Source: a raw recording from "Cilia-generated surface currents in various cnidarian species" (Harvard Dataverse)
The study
Live cnidarians of many groups (corals, anemones, corallimorpharians, zoanthids, octocorals, hydrozoans, scyphozoans, cubozoans, a staurozoan) were filmed with fluorescent beads to trace any water movement along the body surface. There are usually three specimens or colonies per species; no treatments or controls are recorded.

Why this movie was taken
It is one of three Cladonema recordings in this survey, not chosen for what it shows. Cladonema is a hydrozoan with polyp and medusa stages; the stage filmed and its orientation are not recorded. A concentrated suspension of 1-5 µm beads was added at an unrecorded time. Magnified colour video under red fluorescence lighting: beads are bright dots, clumps or clouds, and discs when out of focus; glow enlarges them. Cilia are not labelled and no tissue stain is recorded. The round black border is the edge of the optics. Excerpt from 12.0 to 32.0 s of a 122 s video, chosen for a steady view: 300 frames, 0.0667 s apart, one in two kept, shrunk 2.25x, margins cropped. Scale unknown. Beads can also move by sinking, leftover flow or the animal's own movements, or stick in mucus; whole-view shifts and focus or brightness changes can come from the camera or operator.

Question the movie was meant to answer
Do beads near the animal move, and if so where, in what direction and how steadily?

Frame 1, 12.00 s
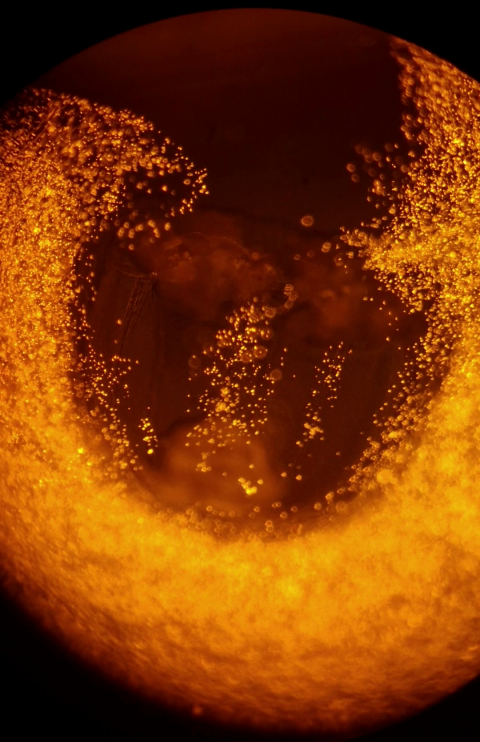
The animal is most likely a Cladonema medusa: the beads outline a rounded, transparent body like a bell, though the stage is not recorded. Faint tissue lies near its rounded end, probably the stomach and manubrium around the apex. More tissue and fine lines lie at the opposite end, perhaps the margin with its velum or tentacle bases, so the bell opening probably faces the bead-poor water beyond.

In hydromedusae generally, circular striated muscle on the subumbrella contracts to expel water through the velar opening, and the elastic mesoglea springs the bell back and refills it. Cilia can also drive slower, steadier flow along epithelia. The beads test which of these, if either, moves water here: pulses should give brief, synchronised jumps, while cilia should give continuous drift along the surface.

At this moment the bell excludes the dense suspension around its apex and sides, and scattered beads lie in patches across its outline, either inside the cavity or on the surfaces above and below it. Beside the presumed opening, a tongue of beads curls inward around clearer water. That shape could record an earlier jet or vortex, but uneven bead delivery could also produce it. A single frame shows neither contraction nor flow.

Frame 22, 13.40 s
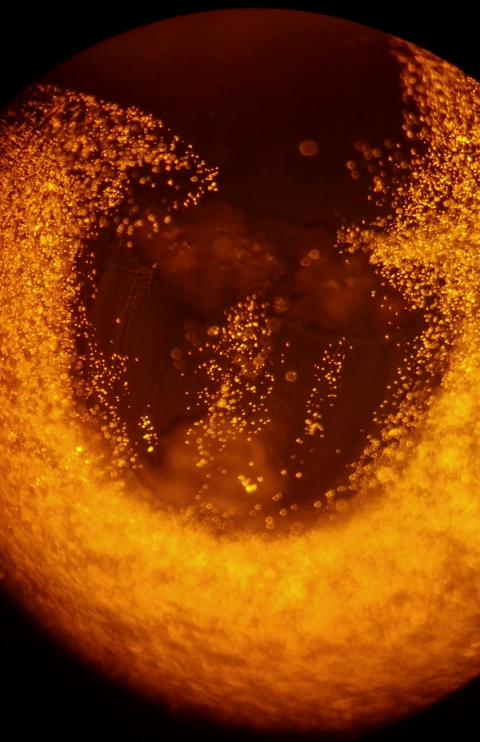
The bell does not pulse in this interval, but it is not quite still: its two marginal tissue masses creep outward while the apical clump follows much less, so the projected bell lengthens by about 4%. Slow elastic re-expansion after an earlier, unseen pulse would explain this. Water also moves locally. Just outside the margin, one defocused bead shifts slightly toward the tissue, then travels outward for about a second at a fairly even pace. The suspension beside both flanks drifts toward the opening, and the tip of the bead tongue creeps toward the middle of the mouth, so its curl is still being shaped by flow rather than being only a relic.

The flank flow is slowest next to the bell and faster farther out, the opposite of what cilia beating on the outer epithelium would give. Inside the outline, several defocused beads drift in different directions while many sharp ones stay put, probably stuck to the epithelium or in mucus. Flow thus differs with depth and place, which argues against a whole-view shift. A refilling bell drawing water toward its mouth is one source; leftover circulation from an earlier pulse or from adding the beads remains possible.

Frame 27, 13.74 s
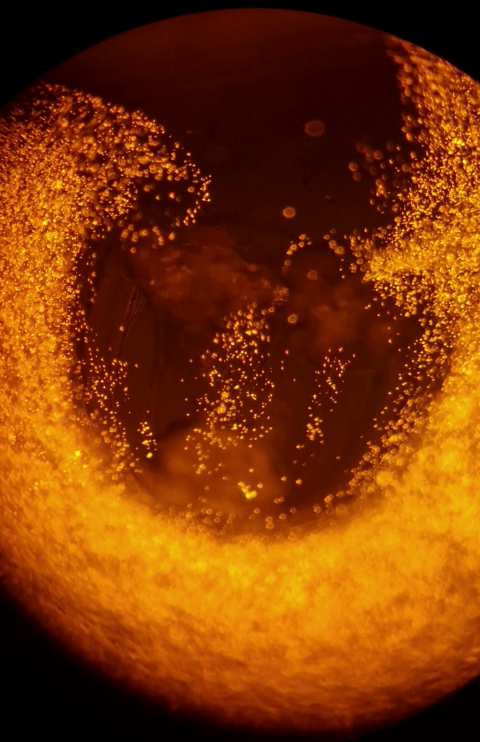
The animal makes a brief, clear pulse that ejects water through its opening. The stroke starts at about 13.47 s: both marginal tissue masses jerk toward the apex, fastest between 13.47 and 13.60 s, and the projected bell is about 9% shorter by 13.74 s. Defocused beads inside the bell converge on the gap between the two masses and string out through it within the same few tenths of a second, with a few emerging beyond the margin. Individual tracks are uncertain, but the sequence favours outflow. It also supports the presumed orientation: the gap is probably the velar aperture, flanked by tentacle bases.

The margin moves about four times as far as the apical clump, while the suspension beside the flank hardly moves. The animal therefore shortens and recoils apex-first; a camera shift would move everything alike, though some tilt could add to the shortening. Subumbrellar muscle contraction, with the velum narrowing the jet, would explain such abrupt flow; steady ciliary beating would not. By the end the emerging beads slow, and the bead farther outside nearly stalls, as expected if expulsion is ending. Refilling is not yet clear.

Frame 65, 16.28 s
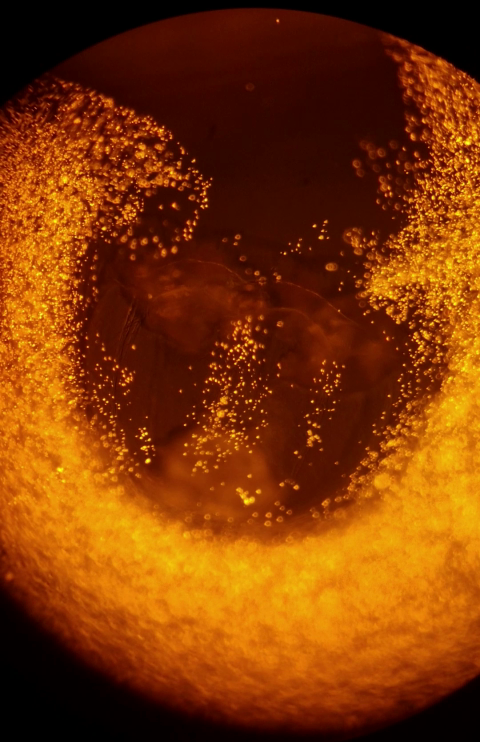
The first outflow fades into a slow recirculation beside the opening while the bell stays shortened, and a second, smaller pulse follows at about 15.5 to 15.7 s. From about 14.1 to 15.4 s the margin and apex hardly move, so the cavity does not visibly refill between these two strokes. Meanwhile one bead just outside the margin moves outward, turns toward the neighbouring bead lobe, then back toward the bell and inward, tracing most of a loop. Hydromedusan contractions generally shed vortex rings at the bell margin, as measured in Eutonina (PMC6784291), so this is probably an eddy left by the pulse. The bead slows until 15.4 s, as an eddy does when viscosity drains it.

Then the marginal masses jerk toward the apex again, nearly three times as far as the apical clump, and more beads appear in the gap. The projected bell shortens by a further 4%, against about 11% for the whole first stroke. This differential, abrupt motion fits renewed subumbrellar contraction; fine marginal lines sharpen too, so tilt may add to it, but a focus shift alone would not move the parts unequally. The curled tongue changes little overall, its sideways creep being briefly pushed back by the stroke.

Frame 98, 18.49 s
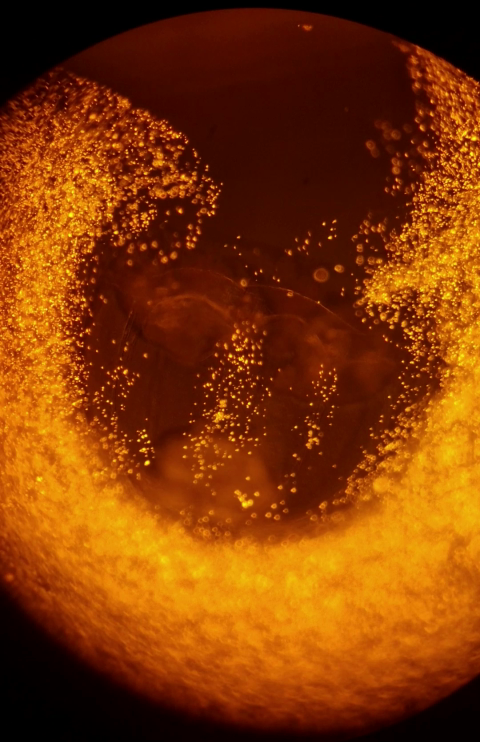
The animal makes a third pulse at about 16.5 to 16.9 s, only a second after the last, then begins to re-expand. The marginal masses jerk toward the apex several times farther than the apical clump, shortening the projected bell by a further 6%, while beads in the gap shift slightly outward. After three strokes with almost no recovery between them, the bell is about a fifth shorter than before the first, although tilt may contribute because the marginal arcs also sharpen. Such summed shortening suggests a short swimming bout in which each contraction arrives before the cavity has refilled; in some trachymedusae, too, successive contractions often start before refilling is complete (PMC8180259).

From about 17.7 s the margin creeps back outward, the start of elastic recovery. From about 17.35 s the gap beads retrace part of their path, and a large defocused disc, probably the bead beside the neighbouring lobe, moves steadily toward the margin. Suspension along the flanks also drifts toward the opening and the curled tongue advances sideways across it. Water drawn toward a refilling bell would explain this, helped by the pulses' leftover eddy, but no bead clearly enters yet. A bead farther out keeps travelling away until about 17.75 s, so the return flow is confined to the rim.

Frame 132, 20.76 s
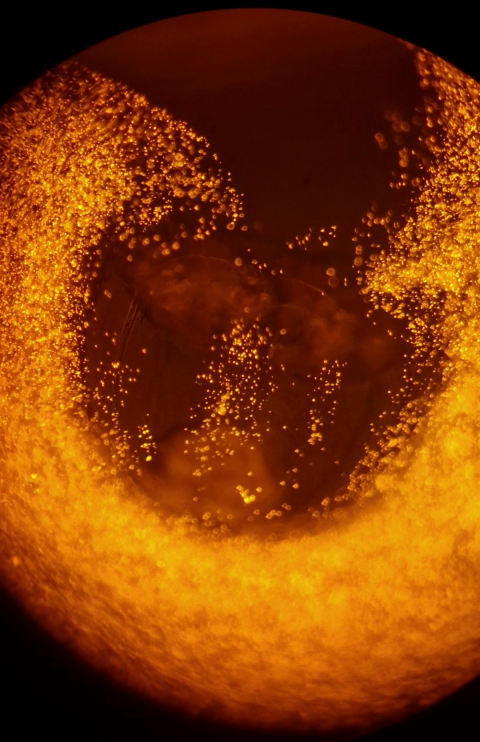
Between pulses the animal slowly re-expands, and water beside its opening keeps circulating. The marginal masses move steadily outward about four times as far as the apical clump does, so the projected bell lengthens by about 8% in this interval, recovering part of what the earlier strokes removed. This gradual recovery fits elastic recoil of the mesoglea after the subumbrellar muscle relaxes, although a slow tilt, hinted at by the fading marginal arc, may contribute.

The suspension on both flanks moves toward the opening throughout, and beside the tongue it turns the rim: the tongue's tip advances across the mouth and bends toward the margin, and the clear pocket beneath it stretches. In Eutonina, water beside the bell likewise passes around the margin into the cavity during relaxation (PMC6784291). A lingering eddy could add to this flow. Ciliary flow along the outer epithelium is less likely, because the beads nearest the flank move slowest.

Actual entry is not yet shown: the large disc approaches the margin only until about 19.2 s, then can no longer be followed, and no bead clearly enters. A defocused bead at the margin creeps outward until about 19.6 s and stalls, partly carried along with the extending rim.

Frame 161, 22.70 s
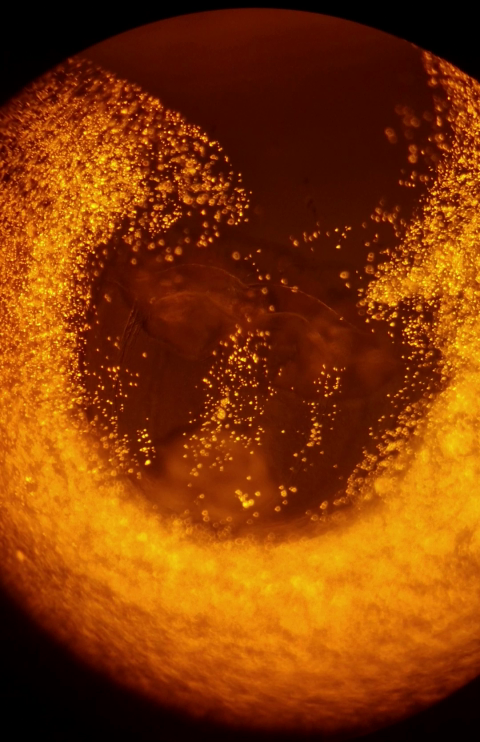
The medusa makes a fourth pulse at about 21.0 to 21.4 s. The marginal masses jerk toward the apex more than three times as far as the apical clump, and the projected bell shortens by about 6%. At the same time a defocused bead appears just outside the opening, near the tip of the curled tongue, and moves outward as it fades, and a bead beside the gap slides along the margin toward the neighbouring lobe. A brief subumbrellar contraction explains this abrupt sequence better than steady ciliary beating. The marginal arcs sharpen and stay sharp, so tilt probably contributes, but not a focus change alone.

This pulse follows the third by about 4.5 s, whereas the first three were about 2 s and 1 s apart, so the rhythm is irregular. In hydromedusae generally, pacemaker neurons in the marginal nerve ring set such rhythms, but this movie cannot show their activity. The stroke pushes the tongue's tip back for a few tenths of a second before its sideways advance resumes, so pulses disturb the circulation. The bell then stays shortened: its margin hardly moves outward again by 22.70 s, and no refilling is visible.

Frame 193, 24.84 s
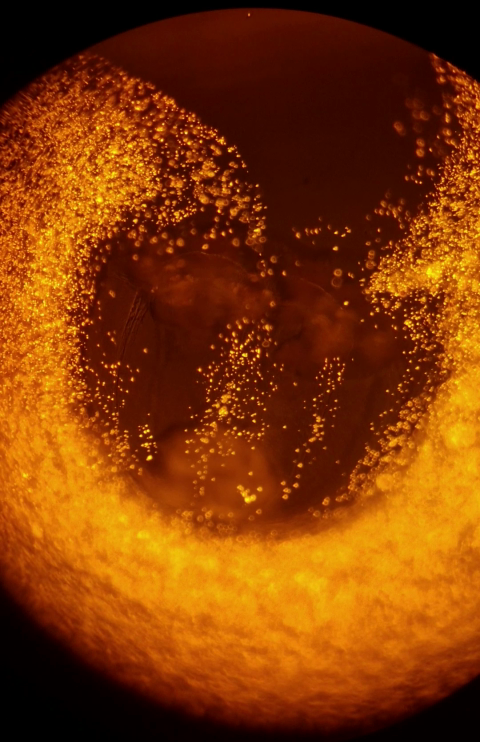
The medusa re-expands without a new pulse, and water outside its opening keeps curling toward the bell. The marginal masses move outward almost four times as far as the apical clump, lengthening the projected bell by about 7%. This unequal, gradual motion fits elastic relaxation after the last stroke; the marginal arcs fade, so tilt may contribute, but a rigid shift of the view would move all parts alike.

As the margin extends, suspension keeps flowing along both flanks toward the opening. The tip of the bead tongue advances across the mouth at a fairly even pace, then bends more toward the margin after about 24.1 s, coming close to the beads already at the gap. Several tip beads swell into defocused discs, so this flow also carries beads in depth. The string of beads just beyond the opening barely moves, so the circulation is strongest on the tongue's side. A refilling bell would draw water this way, with an eddy left by earlier pulses adding to it; ciliary pumping at the margin is possible but not needed. No bead clearly crosses into the cavity yet.

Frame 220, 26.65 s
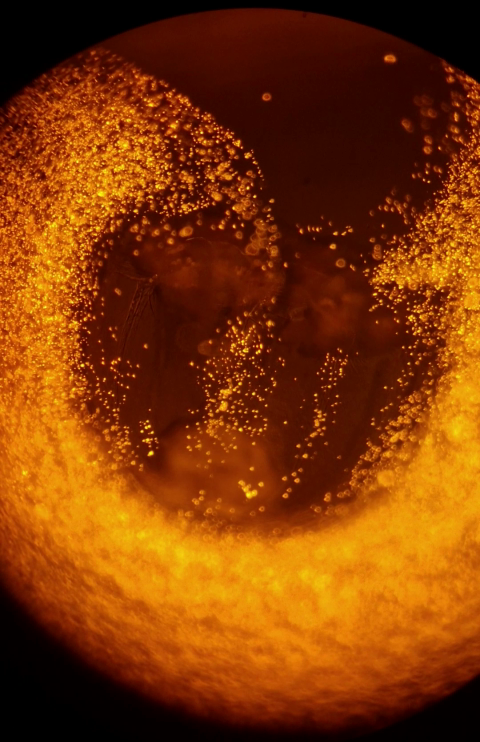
The medusa begins to take in beads through its velar aperture while its bell keeps re-expanding. The tongue's leading beads swell as they change depth, and from about 26.1 s some pass into the gap between the marginal masses, where their images break up beneath the tissue. Faint discs show beside the central bead patch by about 26.0 s and become clearer by 26.65 s. Tracks fade in the gap, so passage above or below the bell is not excluded, but the sequence points to inflow.

Over the same interval the marginal masses move outward more than three times as far as the apical clump, and the projected bell lengthens by about 6%. Elastic refilling is therefore a sufficient explanation for the inflow; tilt may exaggerate the lengthening, but a plain view shift would not separate margin from apex.

Farther out, from about 25.8 s a bead from open water travels toward the mouth at a nearly even speed, much faster than the tongue advances, while another leaves the lobe on the opposite side, moving outward and across the mouth's axis. Such opposed paths suggest that a larger eddy, perhaps from earlier pulses or from bead addition, is superimposed on suction near the rim.

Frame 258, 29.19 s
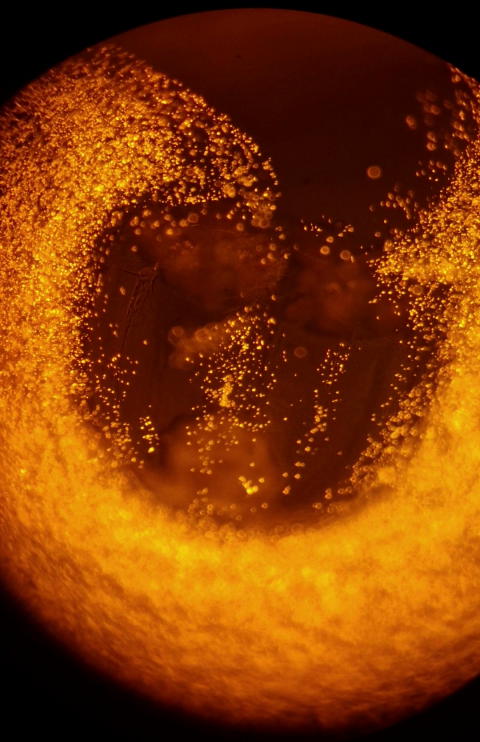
The medusa takes water into its bell through the velar aperture as the bell continues to re-expand. Successive groups of the tongue's leading beads blur and pass inward through the gap between the marginal masses until about 29 s. Meanwhile a growing plume of defocused beads spreads inside the outline, fanning from the central bead patch toward one side, an expected result if a slow jet enters still water and spreads. Beads passing above or below the bell cannot be excluded, because tracks fade in the gap.

The inflow lasts over two seconds, and throughout it the marginal masses move outward about four times as far as the apical clump, lengthening the projected bell by a further 6%. That argues against a new pulse and for gradual elastic refilling. Cilia on the velum, subumbrella or manubrium might help, but the movie does not require them, and tilt could account for some of the lengthening. Outside, the open-water bead slows near 27.9 s, turns across the mouth and speeds toward the opposite lobe, so only water near the rim is captured.

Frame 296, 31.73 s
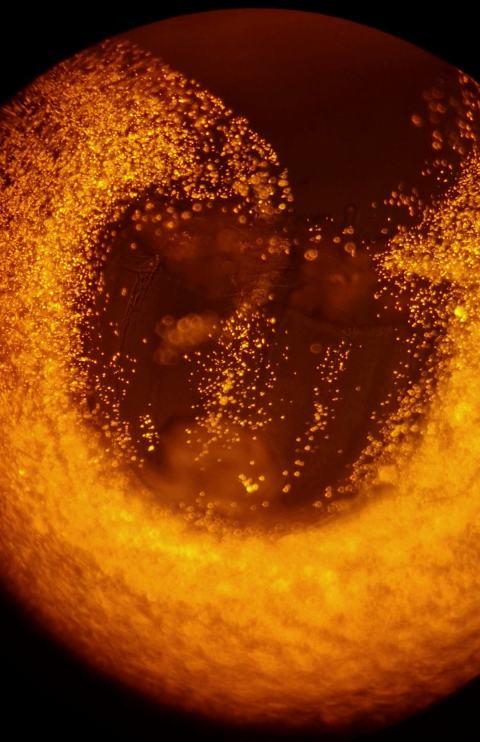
The medusa keeps drawing water through its velar aperture, and the inflow is now easier to follow. From about 29.6 s a fine, faint stream of out-of-focus beads forms below the tongue's tip, and by 31.73 s it lengthens through the gap between the marginal masses to the central bead patch. The tongue keeps edging across the mouth, feeding this stream. Inside the outline, the earlier plume swells into larger discs and shifts slightly away from the central patch toward one side, as if entering water turns aside and changes depth.

The margin still moves outward several times farther than the apical clump, but the projected bell now lengthens by only about 4%, more slowly than before, as expected of an elastic bell nearing its resting shape. No pulse interrupts it. Because the cavity is probably still expanding, the entering water needs no hidden exit. Ciliary pumping or a persisting eddy may add to the inflow, and a path above or below the bell is still not excluded. The open-water bead is lost near the opposite lobe by 29.6 s.

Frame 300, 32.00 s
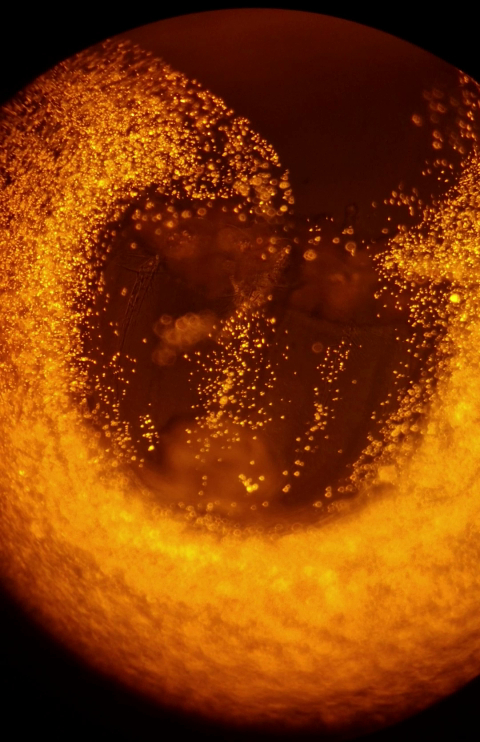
The medusa is still taking in water as the excerpt ends, and no new pulse begins. A group of defocused beads that came from the tongue's tip sits beneath the margin at 31.73 s; by 32.00 s it has drawn out into a narrow streak reaching inward through the gap toward the central bead patch. The stretching advances from the margin into the cavity, as expected when beads entering a narrow inflow are pulled out along it. A second, smaller wisp beside it also lengthens inward.

The margin, bell patches and apical clump make no jerk toward the apex, unlike at every earlier pulse; the margin only continues its slow outward creep. A bright clump beside the bell's flank is nearly still until about 31.80 s, then moves toward the margin while its neighbours hardly shift, which fits water at its depth moving toward the mouth rather than whole-view motion. Elastic refilling remains the simplest cause of the inflow; a ciliary contribution is untested here.

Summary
The animal is probably a Cladonema medusa that moves water through its velar opening in two phases: abrupt pulses and slow refilling. In hydromedusae generally, subumbrellar muscle expels water and elastic mesoglea refills the bell. Here four pulses start at about 13.5, 15.5, 16.5 and 21.0 s. In each, the marginal tissue masses jerk toward the apex about three to five times as far as the apical clump. The first visibly ejects beads through the gap and is the strongest. The first three together shorten the projected bell by about a fifth, with almost no recovery between them. One bead looped beside the margin after the first, as in an eddy shed by a pulse.

Between about 17.7 and 20.9 s, and again from about 22.7 s to the end, the margin creeps outward and the bell re-lengthens, finally slightly beyond its starting length. Meanwhile suspension flows along both flanks toward the opening, and the bead tongue curls across the mouth. From about 26.1 s its leading beads pass into the gap, a defocused plume grows inside, and after 29.6 s a fine stream reaches the central patch. The streak at 31.8–32.0 s extends inward, so refilling is still under way. Tilt may exaggerate the length changes, and passage above or below the bell is not excluded.

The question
Beads move near the animal, and the movie answers where, in what direction and how steadily. At the opening, flow is unsteady and reverses: brief outflow lasting a few tenths of a second with pulses, then probable inflow for seconds, best seen from 26.1 to 32.0 s. Along both flanks the suspension drifts more steadily toward the opening, interrupted by pulses. This flank flow is slowest next to the bell and faster farther out, so it does not look like a current driven by cilia on the outer surface. Most sharp beads on the bell move with the tissue and are probably stuck. The timing fits muscle-driven expulsion and elastic refilling, though muscle and cilia are not labelled; residual eddies, unseen tentacles or internal cilia could add to the slow flow.

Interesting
First, the refilling is slow. Inflow and bell lengthening continue together for at least six seconds, whereas some trachymedusae refill in well under a second (PMC8180259). A second specimen filmed the same way also fills with beads over many seconds and empties within about two, with abrupt movements. Slow refilling might ventilate the cavity or bring in prey. Confidence is moderate for the filling and emptying, low for its function and for elasticity as sole cause. Focal scanning with bead tracking, while muscle contraction is blocked and ciliary beating is checked, would test this.

Second, the pulses are irregular, about 2, 1 and 4.5 s apart, then absent for the last 11 s. They look like a short bout in which contractions sum, followed by rest, but confinement or beads may have disturbed the animal. Confidence is high for the timing, low for the cause. Longer recordings at fixed focus, with and without beads, should measure bell diameter and rhythm.

Third, beads persist in separate patches on the bell, with clear bands between them, from 12.00 to 32.00 s, even through four pulses. Regional mucus or epithelial adhesion could capture particles there. Confidence is moderate that the beads adhere, but low that the pattern is biological rather than uneven delivery. Repeated even bead application, rinsing and mucus staining would distinguish these.

